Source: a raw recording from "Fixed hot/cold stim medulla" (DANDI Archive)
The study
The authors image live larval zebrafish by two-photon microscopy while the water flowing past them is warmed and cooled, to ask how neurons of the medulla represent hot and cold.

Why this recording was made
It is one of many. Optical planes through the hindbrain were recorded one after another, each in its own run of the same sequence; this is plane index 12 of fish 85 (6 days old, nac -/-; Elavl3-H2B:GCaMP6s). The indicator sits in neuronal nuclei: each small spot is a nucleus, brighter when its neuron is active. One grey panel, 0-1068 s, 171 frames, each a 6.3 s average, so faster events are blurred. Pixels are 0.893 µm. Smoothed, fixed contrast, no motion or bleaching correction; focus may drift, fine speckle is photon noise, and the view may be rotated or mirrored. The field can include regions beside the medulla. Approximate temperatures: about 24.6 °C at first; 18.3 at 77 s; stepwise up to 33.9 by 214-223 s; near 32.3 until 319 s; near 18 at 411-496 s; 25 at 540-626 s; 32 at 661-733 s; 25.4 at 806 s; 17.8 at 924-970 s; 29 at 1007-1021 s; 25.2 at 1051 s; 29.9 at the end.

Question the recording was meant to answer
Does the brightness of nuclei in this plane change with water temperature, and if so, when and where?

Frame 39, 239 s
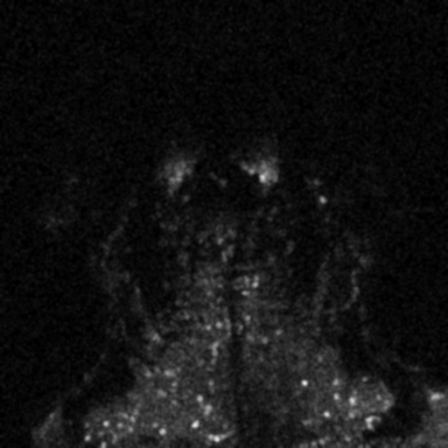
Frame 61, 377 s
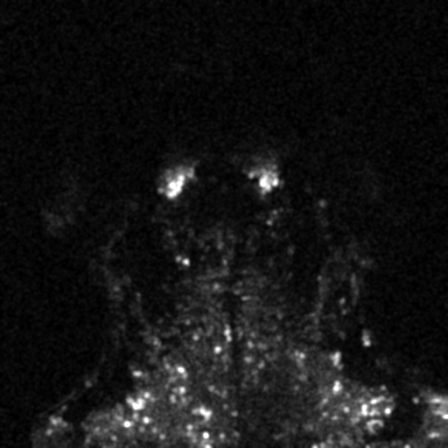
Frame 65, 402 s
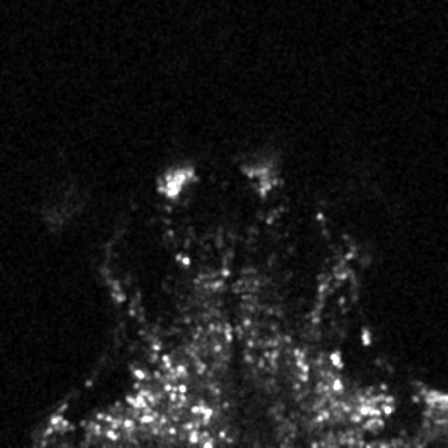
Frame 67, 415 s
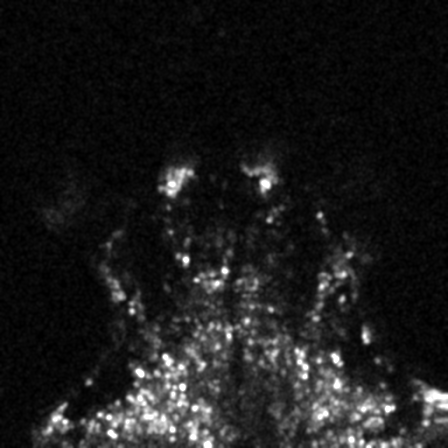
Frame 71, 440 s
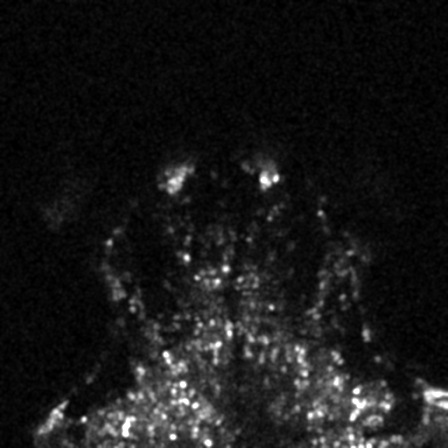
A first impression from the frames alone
A pair of nuclei lights up on return to about 25 °C after both early cold periods. At 119 s and again at 547 s a bright stacked pair sits at nearly the same offset from the midline. Both times the water had recently rewarmed to about 25 °C and most cold-recruited cells had gone quiet. The pair is not bright in sampled frames during deep cold, or at 151 s and 578 s. This could be a brief 'cold has ended' or return-to-neutral signal, which the notes do not describe. The main alternative is that the same tissue depth returns after each cold period and shows the same spontaneously active pair: the paired clusters have the same triangular shape at both times.

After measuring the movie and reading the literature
Flickering neuron pair, not specific to cold's end
Two neighbouring nuclei that light up together when cold water returns to 25 °C also flash together before the first cooling, while the water cools, and late in the long cold spell, so they do not specifically mark the end of cold, although they were lit more often than usual just after two cold periods.

In one six-day zebrafish larva, two nuclei lying one above the other, about 20-25 µm from the midline, are bright at 113-119 s and again at 546 s, soon after the water has rewarmed to about 25 °C. That sighting is right: the positions agree within 2 pixels, so these are very probably the same two cells.

The tests needed for a 'cold has ended' signal are exclusivity, enrichment at matched depth, repetition at a third return, and recurrence in other recordings. The first failed. Of 12 joint bouts, 8 lie outside the return windows: at 19 s before any cooling, at 57 and 75 s while cooling, at 471-502 s at the end of the long cold, and four times between 885 and 961 s (crops). Sparse stills hid these.

The second came out partly against my reading. The pair is jointly bright in 6 of 12 window frames but in 0 of 16 depth-matched frames outside them, and after the second cold in 3 of 6 early but 0 of 10 later frames at the same temperature. The two strongest joint frames are the reported ones. Yet consecutive frames are not independent, the windows were chosen knowing the finding, and shifting the events around the recording gives p = 0.035-0.09. A modest bias after cold therefore stays open.

The third is barely readable: no joint bout follows the third cold, but that ramp is fast and the tissue displaced. The fourth found no convincing repeat in four other recordings, though that filter tests exclusivity only and the pair itself fails it.

Focus alone does not explain the flicker. The pair is dark at frames 21-22 and lit at 23 while the tissue pattern barely changes. Depth may still distort comparisons, especially in heat. Averaging over 6.3 s blurs timing but cannot make matching spots.

The two nuclei are synchronous in frames 2-26 (r = 0.90; ring controls at most 0.30) and later partly separate. The lower stays active in late cold and rewarming, so its second 'return' response may be a tail of cold drive; this is inferred. A spacing near 19 s is only suggestive.

No source paper is linked. The nearest opened work reports spontaneous hindbrain oscillation (PMC5608914) and temperature-dependent spontaneous dynamics (PMC10171858); identity with those circuits is untested. I conclude, at about 70%, that this is an intermittently active pair with some cold drive. Its cause, and any true post-cold bias, remain untested.

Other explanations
(1) Return-biased signal: not exclusive, but more likely just after cold. For: 6 of 12 window frames against 0 of 16 depth-matched outside, early 3 of 6 versus late 0 of 10 at the same 25 °C, the two strongest joint frames. Against: circular-shift p only 0.035-0.09; joint bouts before cold, in cooling and in cold; none on the third rewarming (0 of 4-5 frames, but a fast ramp with similarity 0.46-0.70); only two returns that can be read, one fish. About 18%.
(2) Dedicated, exclusive 'cold has ended' signal: contradicted by 8 of 12 bouts. About 2%.
(3) Depth artefact, with a steadily bright pair leaving the plane. For: f20 and f88 are alike (0.84); similarity falls in heat and cold. Against: dark in 13 of 27 depth-matched frames, lit at 0.52-0.69. About 7% as main cause; it probably distorts counts elsewhere.
(4) Different cells at the two times: coordinates agree within 2 px, though a cell just above or below is not formally excluded. About 2%.
(5) One object or optical spread: 14 px (13 µm) apart, ring controls at most r = 0.30, and they decouple (B alone 515 s, A alone 603 s). About 1%.

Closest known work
Nearest opened: PMC5608914 (passages): self-oscillating hindbrain population, period 19.9 ± 4.8 s with eyes fixed, mainly rhombomeres 1-3. Same: spontaneous recurring hindbrain activity. Differs: large left-right antiphase ensemble; here brief bouts of two cells, no strong antiphase partner found, position not registered.
PMC10171858 (opened at passages): water temperature, 18-33 °C, changes the time scale of spontaneous activity in the hindbrain turning region. Differs: population persistence, not a pair during ramps.
PMC4841782 (not opened; abstract): maps that region. PMC10624821 (not opened; abstract): fly thermosensory ON transients, stimulus-locked.
Left as new: only a possible excess of joint bouts in one pair just after two cold periods, unproven.

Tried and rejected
- CORRECTION to my first version: it listed 138 s (f23) as outside the return windows; f23 is inside. It also underplayed that all 6 depth-matched joint frames (f19, 20, 23, 86, 88, 89) are at a return.
- First trace script failed and was rewritten.
- Registration search (±10 px) hit its limit in several hottest frames; absence there is not used as evidence. Hot 'silence' may be partly depth.
- Number of nuclei active at both returns is not raised: 10 against controls 2-31; 21 against median 27. Against this, z12 fish 90 had 91 against median 50 (range 21-207), within range and none selective.
- Antiphase partner: negative correlations belong mostly to low-variance traces.
- About 19 s rhythm: suggestive only.
- Cannot be run here: repeated cold-to-neutral steps, an activity-independent marker, simultaneous adjacent planes.
- Data handling: each frame averages 15 raw frames (6.3 s), so brief events are blurred and rhythms faster than about 12.6 s could alias; smoothing was 1.3 px. No consecutive duplicate frames; f20 and f88 differ. Averaging cannot create two spots at matching places, but sparse stills created the apparent selectivity.

